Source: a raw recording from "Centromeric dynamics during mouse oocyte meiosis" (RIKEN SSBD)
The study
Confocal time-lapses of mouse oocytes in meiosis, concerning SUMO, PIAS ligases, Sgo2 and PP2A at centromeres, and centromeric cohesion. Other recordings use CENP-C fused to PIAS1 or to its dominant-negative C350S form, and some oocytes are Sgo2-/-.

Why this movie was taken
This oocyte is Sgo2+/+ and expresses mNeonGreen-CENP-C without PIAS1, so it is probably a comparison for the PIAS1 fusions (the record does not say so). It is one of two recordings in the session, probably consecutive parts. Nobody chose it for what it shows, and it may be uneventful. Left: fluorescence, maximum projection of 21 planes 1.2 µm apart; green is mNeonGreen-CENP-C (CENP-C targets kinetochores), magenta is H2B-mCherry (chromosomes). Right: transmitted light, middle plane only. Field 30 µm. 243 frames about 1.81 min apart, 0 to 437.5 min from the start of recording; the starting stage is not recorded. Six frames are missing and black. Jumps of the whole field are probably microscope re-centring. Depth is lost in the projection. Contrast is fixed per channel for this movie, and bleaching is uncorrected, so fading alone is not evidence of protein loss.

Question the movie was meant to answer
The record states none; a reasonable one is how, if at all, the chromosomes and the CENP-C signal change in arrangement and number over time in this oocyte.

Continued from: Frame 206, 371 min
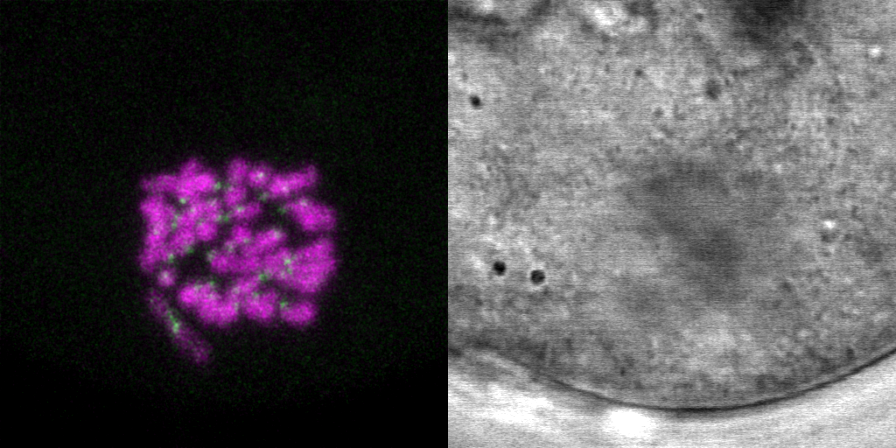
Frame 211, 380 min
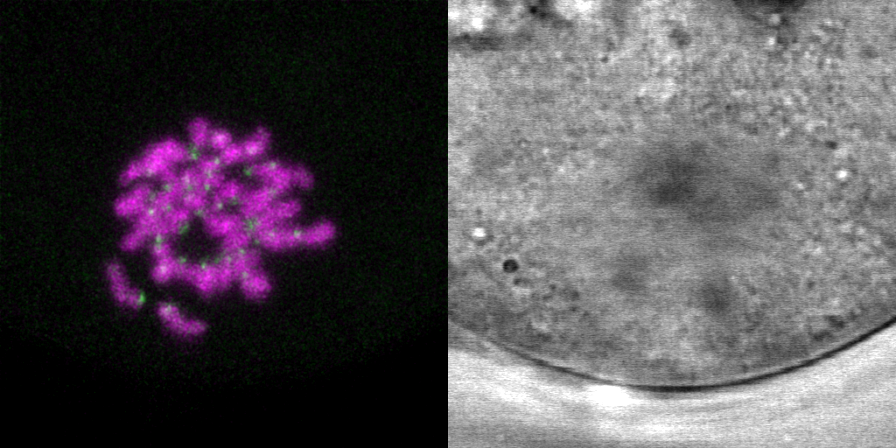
The oocyte probably remains in prometaphase II, but the thin body at the array's edge comes apart into two. Its paired CENP-C spots move from about 0.6 µm apart at 371 min to 1.1 µm by 374 min. From 376 min two chromatin rods lie end to end across a gap, each with CENP-C at its facing end, and the spots are about 1.7-2.2 µm apart. The cortical straggler opened in the same way at 345-354 min. This favours the earlier alternative of two bodies, or a dyad whose centromeric link has stretched beyond what H2B shows. If they are sisters, cohesion has stretched or weakened here despite Sgo2; two edge-on dyads drifting apart are also possible. The kinetochores trail rather than lead, so this does not look like anaphase pulling.

In the main array, by 378-380 min the central gap opens further, with many CENP-C spots around it and arms radiating outward. That strengthens the reading of a prometaphase belt around microtubules, probably seen near the spindle axis. No other chromosome clearly separates, so general anaphase II is unlikely.

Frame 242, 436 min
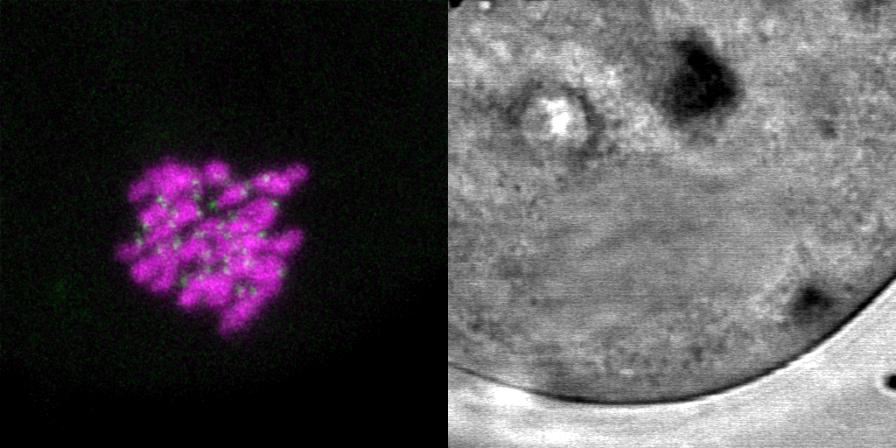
The oocyte continues prometaphase II congression by recapturing its stragglers, and its chromosomes probably approach a metaphase II arrangement. The end-to-end pair comes back together: its facing CENP-C spots close from about 2 µm apart at 380 min to about 1.2 µm by 381 min and stay near 1.1 µm at 389 min. By 391 min a splayed, V-shaped body joins the array on that side, probably the same pair. Such recoil fits sisters still linked by Sgo2-protected centromeric cohesin, so the earlier suggestion of failed cohesion is weakened, though intermittent contact between two dyads remains possible.

A second chromosome on the opposite side does much the same. It stands clear as a V by 387 min, opens by 394 min into two rods with facing CENP-C spots about 2 µm apart, and is stretched out until 403 min. It lies against the array by 409 min and is absorbed by 418 min, as if its kinetochores were recaptured. Repeated opening and return suggests peripheral dyads being stretched at the centromere before they settle, rather than one chromosome failing.

By 427-436 min the central gap has mostly filled, and many chromosomes lie roughly parallel in an array about 12-13 µm across. The surrounding granule-poor, faintly streaked cytoplasm is probably spindle. No narrow plate or sister segregation is visible.

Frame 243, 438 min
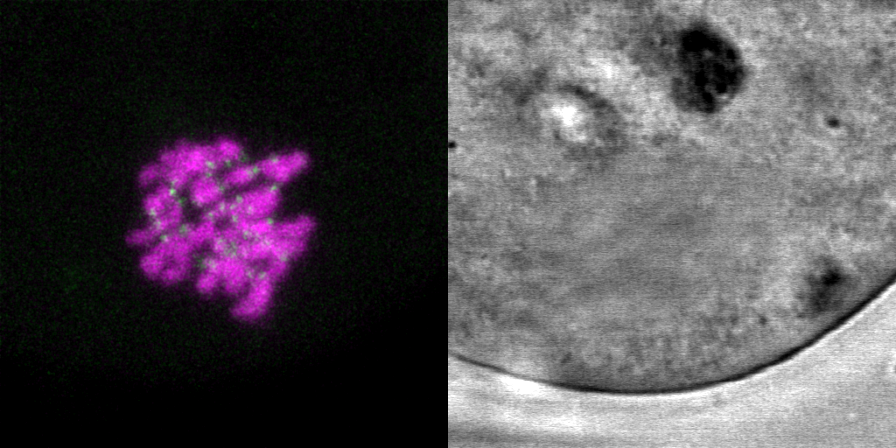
The oocyte ends the recording still in prometaphase II or early metaphase II, with its chromosomes held in one array and sister segregation not begun. The array stays about 12-13 µm across, and most peripheral arms keep their places. Inside it, small gaps between neighbours open and close as chromosomes shift by up to about 1 µm. Such jostling fits kinetochores still adjusting their microtubule attachments, though a slight tilt could contribute. The array and the surrounding oocyte move together by about 1 µm, and cytoplasmic bodies change focus, so this is not spindle migration.

CENP-C remains scattered through the array, often as close spots, with no second chromatin set and no stragglers. Sister centromeres therefore probably remain joined, as Sgo2 protection through meiosis I should leave them. Unfertilised mouse oocytes normally arrest at metaphase II, but the movie ends too early to show arrest here.

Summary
In meiosis I, crossovers and arm cohesion hold homologues together as bivalents while paired sister kinetochores pull toward one pole. Separase then cuts arm cohesin, and Sgo2-PP2A protects centromeric cohesin so that sisters stay joined for meiosis II. This oocyte's chromosomes behaved as that course predicts. Its plate was seen edge-on by about 22 min and, as the spindle rolled, turned to show 20 bodies, most with CENP-C at two places (74, 170 min). It held metaphase I, with spindle tilt drifting, until 221 min. From 222 min the bivalents gave way to many smaller bodies, and by 231-233 min two sets had parted, CENP-C mostly leading poleward. One set left view by 237 min, so polar body extrusion was not seen. The retained chromosomes stayed condensed while CENP-C spread along their chromatin, then lost that signal as they dispersed to about 21 µm (307-335 min). They regathered by 367 min around a gap, probably a prometaphase II belt, and at 438 min formed one array without sister segregation. Cohesin, separase and Sgo2 were not imaged, so their roles are inferred.

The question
Both arrangement and CENP-C changed. Chromosome arrangement is clear: separate bivalents (170 min), homologues separating (222-233 min), dispersal (336 min) and recongression (367-438 min). Number is clear only in metaphase I, with 20 bodies. After anaphase the near set resolved into roughly 18, close to the 20 dyads expected, but later overlap prevented counting. CENP-C sat at two places on most bivalents and led poleward in anaphase. It then also covered the whole chromatin, at four to five times the metaphase I level relative to H2B, until about 307 min, and by 335 min was again mainly discrete spots. Those late spots are dimmer; bleaching leaves loss from kinetochores unproven. An exact kinetochore count was never possible. With no PIAS1 fusion compared here, no effect of PIAS1 can be judged.

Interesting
1. CENP-C spread onto chromatin between the divisions and left it as the chromosomes dispersed. A second oocyte of the session showed both changes and a similar start of dispersal, about 110 min after its anaphase I, so neither is peculiar to this cell. Others have proposed that cyclin B1-Cdk1 only partly recedes between the divisions (PMC12436617); such a dip could drive the change, but this is a guess, and overexpression may exaggerate it. A Cdk1 sensor, tubulin and endogenous CENP-C staining would test it.

2. Peripheral chromosomes opened into two bodies with facing CENP-C spots about 2 µm apart (345-354, 376-380 and 394-403 min); the last two visibly closed again. They could be dyads whose centromeric link stretches and recoils, or touching dyads. I have moderate confidence in the former. Faster, finer z-stacks with Rec8 or Sgo2 labelling, compared with Sgo2-/- oocytes, would help.

3. Chromatin-free CENP-C-channel patches lay 8-14 µm from the chromosomes, on the pole-facing sides, and their direction broadly followed the bivalent axis (0-30, 118-136, 197-221 min). The second oocyte had them at both poles too. Acentriolar MTOCs merge into the poles of mouse oocyte spindles (PMC4501430), so spindle-pole material is likely, though whether it holds CENP-C is unknown. Pericentrin with endogenous CENP-C staining, uninjected oocytes and mNeonGreen alone would distinguish this from autofluorescence.

